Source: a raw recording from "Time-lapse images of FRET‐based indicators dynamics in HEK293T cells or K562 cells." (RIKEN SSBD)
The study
Clustered protocadherins are cell-surface adhesion proteins involved in neuronal self-recognition. The dataset uses acceptor photobleaching to test FRET indicators of their binding between cells, comparing original with optimized linkers and matched with mismatched pairs.

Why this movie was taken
It is one of several recordings of a mismatched pair with optimized linkers. Two separately transfected live human HEK293T populations were mixed and imaged 24 h later (Olympus FV1000 confocal, 60x, one plane). One expresses mouse γB2 with the donor mTurquoise2 in EC1; the other a γB2γA3 chimera (γB2 with EC2-EC3 from γA3) with the acceptor Venus in EC5. Both lack the intracellular domain. Both panels show the same 27.6 x 7.2 µm field: top, cyan, donor (405 nm excitation); bottom, yellow, acceptor excited directly at 515 nm, not a FRET channel. 60 frames, about 1.04 s apart, 0 to 61.5 s. Between frames 10 (9.4 s) and 11 (10.6 s), a full-power 515 nm pulse was aimed at an undrawn 2.8 µm circle, about 74% from the left and 40% from the top of each panel. Lightly smoothed, enlarged 3x, 0.046 µm per pixel; fixed contrast per channel, no drift or fading correction. The brightest acceptor pixels saturate. Temperature unknown.

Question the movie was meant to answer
Does donor or acceptor signal change in the targeted spot after the pulse, and how does it compare with elsewhere?

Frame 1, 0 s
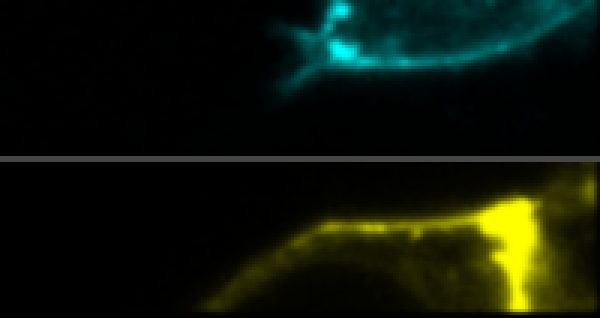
These human HEK293T cells display engineered clustered protocadherins, and the experiment asks whether a mismatched pair comes close enough across a cell contact for FRET. In other work, protocadherins bind in trans as antiparallel dimers through EC1-EC4, pairing EC1 with EC4 and EC2 with EC3, and EC2-EC3 largely set the specificity. γB2 and the chimera share γB2 EC1 and EC4 but differ at EC2-EC3, so they should bind poorly. Bleaching Venus will remove the acceptor; any mTurquoise2 it had been quenching should then brighten locally.

Before the pulse, the donor cell carries mTurquoise2 along its lower membrane, with dim interior signal probably from protein in the secretory pathway. Its membrane sends out thin processes near two bright accumulations of uncertain origin. The acceptor cell's upper membrane follows nearly the same line, so the two surfaces appear apposed, and the target lies on this stretch. Neither protein is strongly concentrated there, as expected for weak binding, but apposition alone cannot reveal binding.

Just beyond the target, Venus saturates at a junction with no matching donor enrichment. Faint Venus on both sides suggests two acceptor cells, where identical chimeras could bind homophilically and accumulate.

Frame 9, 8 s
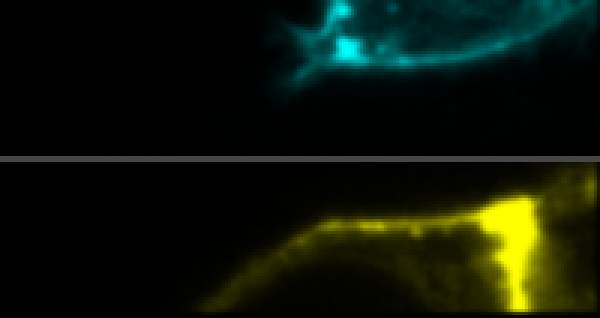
The contact keeps its structure before the pulse. Venus along the apposed membrane and at the saturated junction keeps the same pattern, and mTurquoise2 along the facing membrane holds its level within about 2%, with no trend. Neither protein gathers at or leaves the target over these 8 s. Routine imaging slowly bleaches the acceptor, by about 6% at the target, without any donor rise to match. That gives a usable baseline, though a steady donor level cannot show whether any FRET is present.

The donor cell is more active at its free corner. The lower accumulation, at first drawn out along the membrane, gradually becomes more compact and shifts slightly inward, while the thin processes beside it bend and change reach. This is probably actin-driven remodelling of a fold or ruffle, although a cluster of endosomes is possible. Small donor puncta inside the cell come and go, probably vesicles crossing the single optical plane. This motion lies several micrometres from the target, but it makes that corner a poor reference for the donor's response.

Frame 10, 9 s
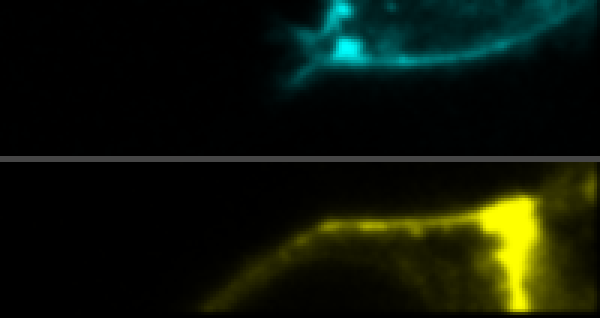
The contact does not visibly change over this last second before the pulse. mTurquoise2 along the donor membrane at the target and Venus along the apposed acceptor membrane keep their levels and positions, and the Venus-rich junction holds its shape. This is therefore the closest reference for judging what the bleach does.

In the donor cell, the small punctum that stood out at 8 s just inside the membrane, near the compact accumulation, is gone, leaving only the diffuse patch that already lay around it. A vesicle crossing the focal plane would probably explain so brief an appearance, although a single one-second step cannot separate that from noise. It lies outside the target, so it says nothing about FRET.

Both proteins lack their intracellular domain, so cytoplasmic interactions through it cannot hold them in place. If the chimera is mobile, unbleached Venus could diffuse into the target after the pulse, making the first frames afterwards the cleanest test for donor unquenching.

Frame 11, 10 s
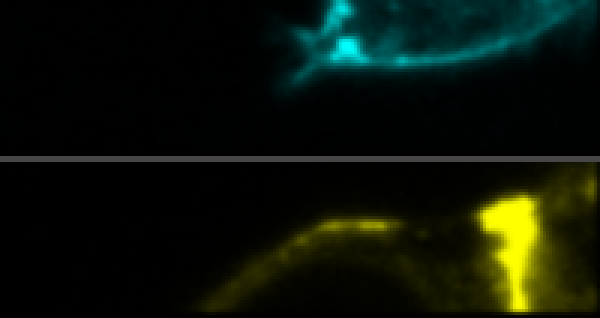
The pulse has destroyed Venus fluorescence along the targeted stretch of the acceptor cell's membrane. The line that ran from the free edge to the Venus-rich junction now has a gap roughly 3 µm long, close to the size of the aimed circle, with only about 10–20% of the signal left. The chimera itself is probably still there with its fluorophore bleached, because Venus on both sides keeps its position. The free-edge segment beside the gap has lost about a tenth, the junction's flank facing the target has dimmed, and saturation could hide loss deeper in. The gap's fairly sharp edges suggest little chimera has yet diffused in. A faint spot persists just inside the membrane, where a small inward bulge lay before, perhaps an incompletely bleached endocytic structure.

mTurquoise2 on the donor membrane facing this gap does not brighten: it stays within about 2% of its pre-pulse level, inside its normal scatter. In recordings of matched γB2 and matched chimera pairs from the same dataset, the facing donor rises by about 15–20% in this first frame. So few of the donors here were strongly quenched by Venus, as expected for poor γB2–chimera binding, though a rise of a few percent could be missed.

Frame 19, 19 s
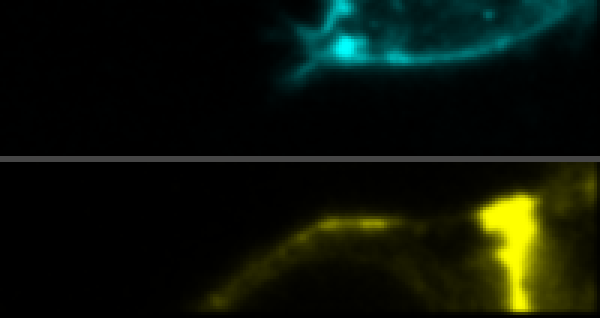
The chimera is refilling the bleached stretch only slightly, if at all. Nine seconds after the pulse the Venus gap still separates the free-edge segment from the junction, although its free-edge border has softened, with a faint tail reaching inward. A few chimeras may be diffusing in. A freely mobile membrane protein would often refill a spot this size within seconds, so most of the chimera here is probably slow, perhaps held by cis clustering or crowding. The residual Venus spot just inside has also faded, probably by moving out of plane or dispersing.

mTurquoise2 facing the gap stays at its pre-pulse level, giving no sign of delayed unquenching. At the target's free-corner edge, the donor membrane has carried a small punctum since before the pulse. From about 17 to 19 s a second patch brightens beside it, on the side away from the gap, raising this short stretch by about 14%. Unquenching should be immediate and should lie opposite the bleached acceptor, so this is more likely a small fold or a vesicle near the membrane. The neighbouring accumulation remains compact, and at 19 s a shoulder begins to show on its inward side.

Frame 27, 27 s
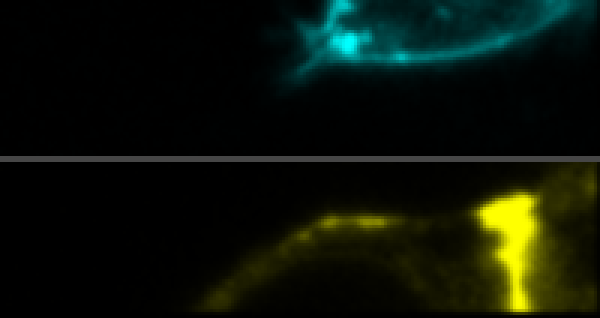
The acceptor membrane still has not refilled, about 17 s after the pulse. Venus stays nearly absent between the free-edge segment and the junction, with only the same faint tail at the gap's free-edge border. This strengthens the case that most of the chimera moves slowly. Supply may also be limited: the junction is the largest nearby store, but chimeras there are probably held by homophilic binding. Slow bleaching by imaging, about a tenth of the neighbouring Venus since the pulse, could hide a little recovery.

Across the gap, mTurquoise2 remains level, so there is still no sign of appreciable FRET before the pulse. The extra donor patch at the target's free-corner edge is gone by about 20 s, leaving the punctum that was there before the pulse. Lasting unquenching would not vanish this way while the acceptor stays bleached, which favours a fold or vesicle.

The donor cell's bright accumulation loses its compact form: from about 20–21 s it becomes irregular and extends a short lobe inward, so its compaction was a passing phase of remodelling. Deeper inside, a vesicle seen at 19 s appears to move about 2 µm toward the free corner by 21 s, then stays nearly in place as a short rod through 27 s. If this is one vesicle, the run at about 1 µm per second followed by a pause would suit motor-driven transport.

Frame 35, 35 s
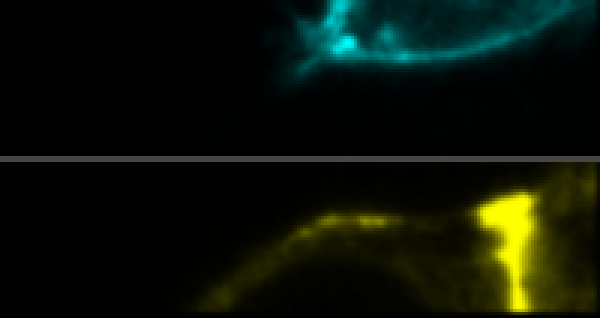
The donor cell's free corner appears to shed a small mTurquoise2-bearing compartment. The lobe on its bright accumulation separates into a distinct punctum by about 31 s, stays close by while dimming, and at 35 s a broader patch lies roughly half a micrometre farther inside. The accumulation itself becomes smaller. Together this suggests a vesicle or tubule budding from an endosome cluster or membrane fold, perhaps carried inward along the cytoskeleton. The last step could instead be a second structure entering the optical plane. This makes the endosomal explanation raised earlier more plausible, without excluding a ruffle.

At the contact, the chimera's bleached stretch remains open about 25 s after the pulse. The Venus segment at its free-edge border may reach slightly farther in, but hardly beyond frame-to-frame flicker, so exchange remains slow. Facing it, mTurquoise2 stays level by eye, and the small donor punctum stays at the target's edge without spreading into it. Detectable FRET in this mismatched pair still has no support.

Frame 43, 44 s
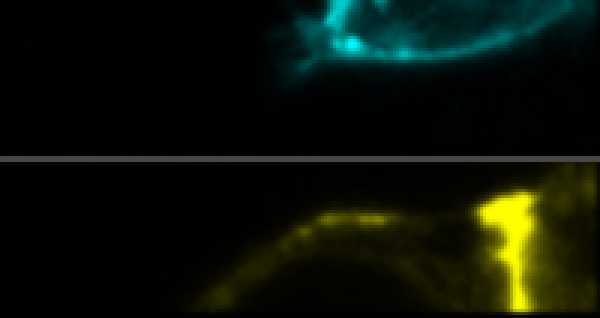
The donor cell's mTurquoise2-bearing compartment moves deeper into the cytoplasm. The patch beside the accumulation leaves after 36 s and can be followed inward from frame to frame, covering about 1.5 µm by 39–40 s. It then lingers at the edge of the field. Its speed of about 0.5 µm per second would suit motor-driven endosome transport, and the intermediate positions make a single carrier more likely than a second vesicle entering the optical plane. A diffuse haze stays nearer the membrane. The parent accumulation shrinks and loses signal, and a fainter punctum begins to stand apart on its free-edge side by about 42 s.

The chimera shows no further recovery 34 s after the pulse: the Venus tail at the gap's free-edge border has not advanced, so its possible extension at 35 s was probably flicker. Facing the gap, mTurquoise2 shows no rise and sits a few percent below its starting level, while the small donor punctum persists just at the target's edge. The mismatched pair still gives no evidence of FRET.

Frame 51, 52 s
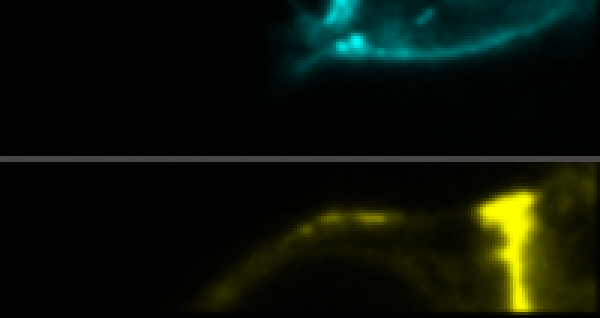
The donor cell's bright accumulation resolves into two mTurquoise2-bearing compartments: the fainter punctum on its free-edge side brightens by 45 s and stands more clearly apart from the larger one. This suggests either a division or neighbouring vesicles separating, which fits an endosome cluster better than a single membrane fold. The compartment that had moved inward is lost by about 48 s. At 50 s the tip of another carrier comes into view from deeper in the cytoplasm; by 51 s it is a rod roughly 1 µm long, nearly 1 µm closer to the contact, and it is still rod-shaped at 52 s. It is probably a tubular carrier travelling outward, and it need not be the same compartment.

At the target's edge, the small donor punctum weakens unevenly and largely merges into the membrane line, again favouring a transient fold or vesicle over unquenching. mTurquoise2 facing the gap shows no rise. Some 42 s after the pulse, the chimera still has not visibly refilled the gap, so its exchange remains slow and FRET in this pair remains undetected.

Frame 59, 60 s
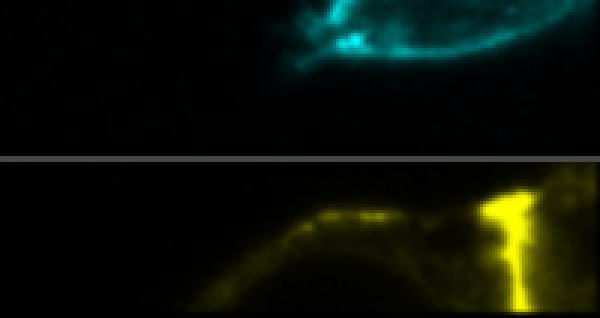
The donor cell carries a mTurquoise2-bearing tubule toward its free corner and then past it. The rod seen at 52 s becomes a compact spot nearer the membrane at 53–54 s, lengthens again along the cell edge at 55 s, and turns inward toward the upper accumulation at 56 s. It runs beside that accumulation at 57 s and passes out of view at the field edge by about 59 s. Followed as one carrier, it covers about 3 µm in 5 s, a speed that would suit motor transport along microtubules. No fusion with either accumulation is seen. The paired puncta briefly blur together at 56 s and stay touching, so the earlier separation was not a completed division.

The chimera's bleached stretch remains largely open 50 s after the pulse. A faint Venus spot just inside it from about 58 s lies where the residual spot was seen after the pulse, and is more likely a vesicle than membrane recovery. mTurquoise2 facing the gap averages about 5% below its starting level, with no rise matching the Venus loss. This fits weak mismatched binding.

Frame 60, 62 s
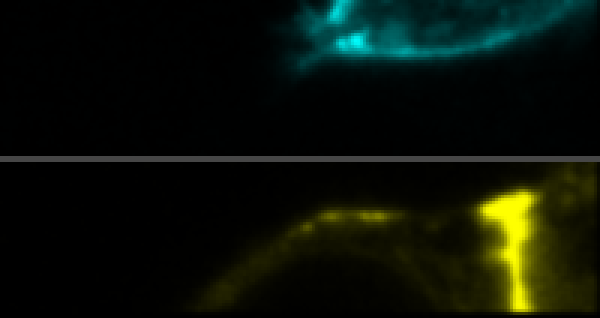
The contact ends the recording much as the pulse left it. The chimera's bleached stretch is still open 51 s after the pulse. The faint Venus spot beneath it keeps its brightness but shifts by about 0.3 µm toward the junction, as a vesicle would, so it gives no sign of membrane recovery, and most of the chimera here probably exchanges slowly.

mTurquoise2 facing the gap does not rise. The donor membrane's slight thickening at the target's free-corner edge softens a little, again more like a fold or vesicle than unquenching. The two compartments at the free corner remain touching.

Overall, removing most of the targeted Venus left the facing donor unchanged, within about 1% over the first five frames, whereas matched γB2 and matched chimera pairs bleached the same way in this dataset brighten by about 14–21%. This is consistent with γB2 and the chimera rarely pairing across this contact. That is not proof of no binding: sparse acceptor, excess unpaired donors or a gap between the membranes could also hide FRET, and a rise of a few percent could be lost in the scatter.

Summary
Two HEK293T populations display clustered protocadherins: one carries γB2 with mTurquoise2, the other a γB2γA3 chimera with Venus. Both lack the intracellular domain. In other work, such proteins bind in trans as antiparallel EC1–EC4 dimers, with EC2–EC3 setting much of the specificity (PMC5001838), so this pair should bind poorly.

From 0 to 9 s the membranes lie apposed, with neither protein strongly concentrated at the target. Venus saturates at a neighbouring junction, probably between two acceptor cells. By 10 s the pulse has bleached Venus along about 3 µm of membrane and on the junction's facing flank. The chimera barely refills that gap by 62 s, while mTurquoise2 opposite shows no rise. Both contact membranes shift together toward the donor cell by 0.3–0.5 µm over the movie; the junction shifts less, which points to cell movement more than stage drift.

The donor cell's free corner remodels throughout. A bright accumulation compacts by 9 s, extends a lobe from about 20 s, appears to shed a compartment (31–35 s) and resolves into two touching puncta (42–52 s), losing about a third of its signal overall.

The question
The acceptor changes clearly: Venus at the target falls to about 10–20% between 9 and 10 s and remains that low to 62 s. The free-edge segment outside the target persists. It dims by about a quarter after the pulse, much as unbleached Venus does in other recordings of the dataset, so most of this is imaging bleaching.

The donor does not change at the target: its mean over the first five frames after the pulse is within about 1% of the five before, as it is on membrane farther along. Late in the movie the target is about 5% below its starting level. The same measurement gives rises of about 21% for a matched γB2 pair and 14% for a matched chimera pair, and none for another recording of this mismatched pair. A patch at the target's edge brightens at 17–19 s beside a punctum present before the pulse, then disappears, which fits a fold or vesicle better than unquenching.

The movie therefore answers the question: bleaching was effective and no FRET is detected, as expected for a mismatch. It cannot prove absence of binding or exclude a rise of a few percent.

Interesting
1. The chimera exchanges slowly: the gap hardly refills in 50 s, even allowing for fading. Matched contacts in the dataset also refill little, so slow exchange does not itself report matched binding. Cis clustering, crowding or limited supply could explain it; in other work γB4 lacking its intracellular domain still forms ordered arrays between HEK293 cells (PMC11830823). Confidence is high for little refilling, low for the cause. Longer recovery recordings with cis-interface mutants and a non-adhesive membrane protein would test it.

2. Venus concentrates at the apparent acceptor–acceptor junction but not at the mixed contact, which could mean the chimeras bind homophilically and sort by identity. The matched chimera pair's donor rise supports chimera–chimera binding. Confidence is moderate, because overlapping membranes or high expression could also brighten the junction. Trans-binding mutants, a neutral membrane marker and z-stacks would separate these.

3. Donor compartments move both ways near the free corner: one leaves the accumulation and travels inward at about 0.5 µm per second (36–40 s), and a tubule comes from deeper inside, passes the accumulations and leaves the field (50–58 s). This suggests endosomal trafficking of γB2. Confidence is moderate for transport and low for recycling, since no fusion or return to the membrane is seen. Rab5 or Rab11 markers, fast volumetric imaging and nocodazole would test it.

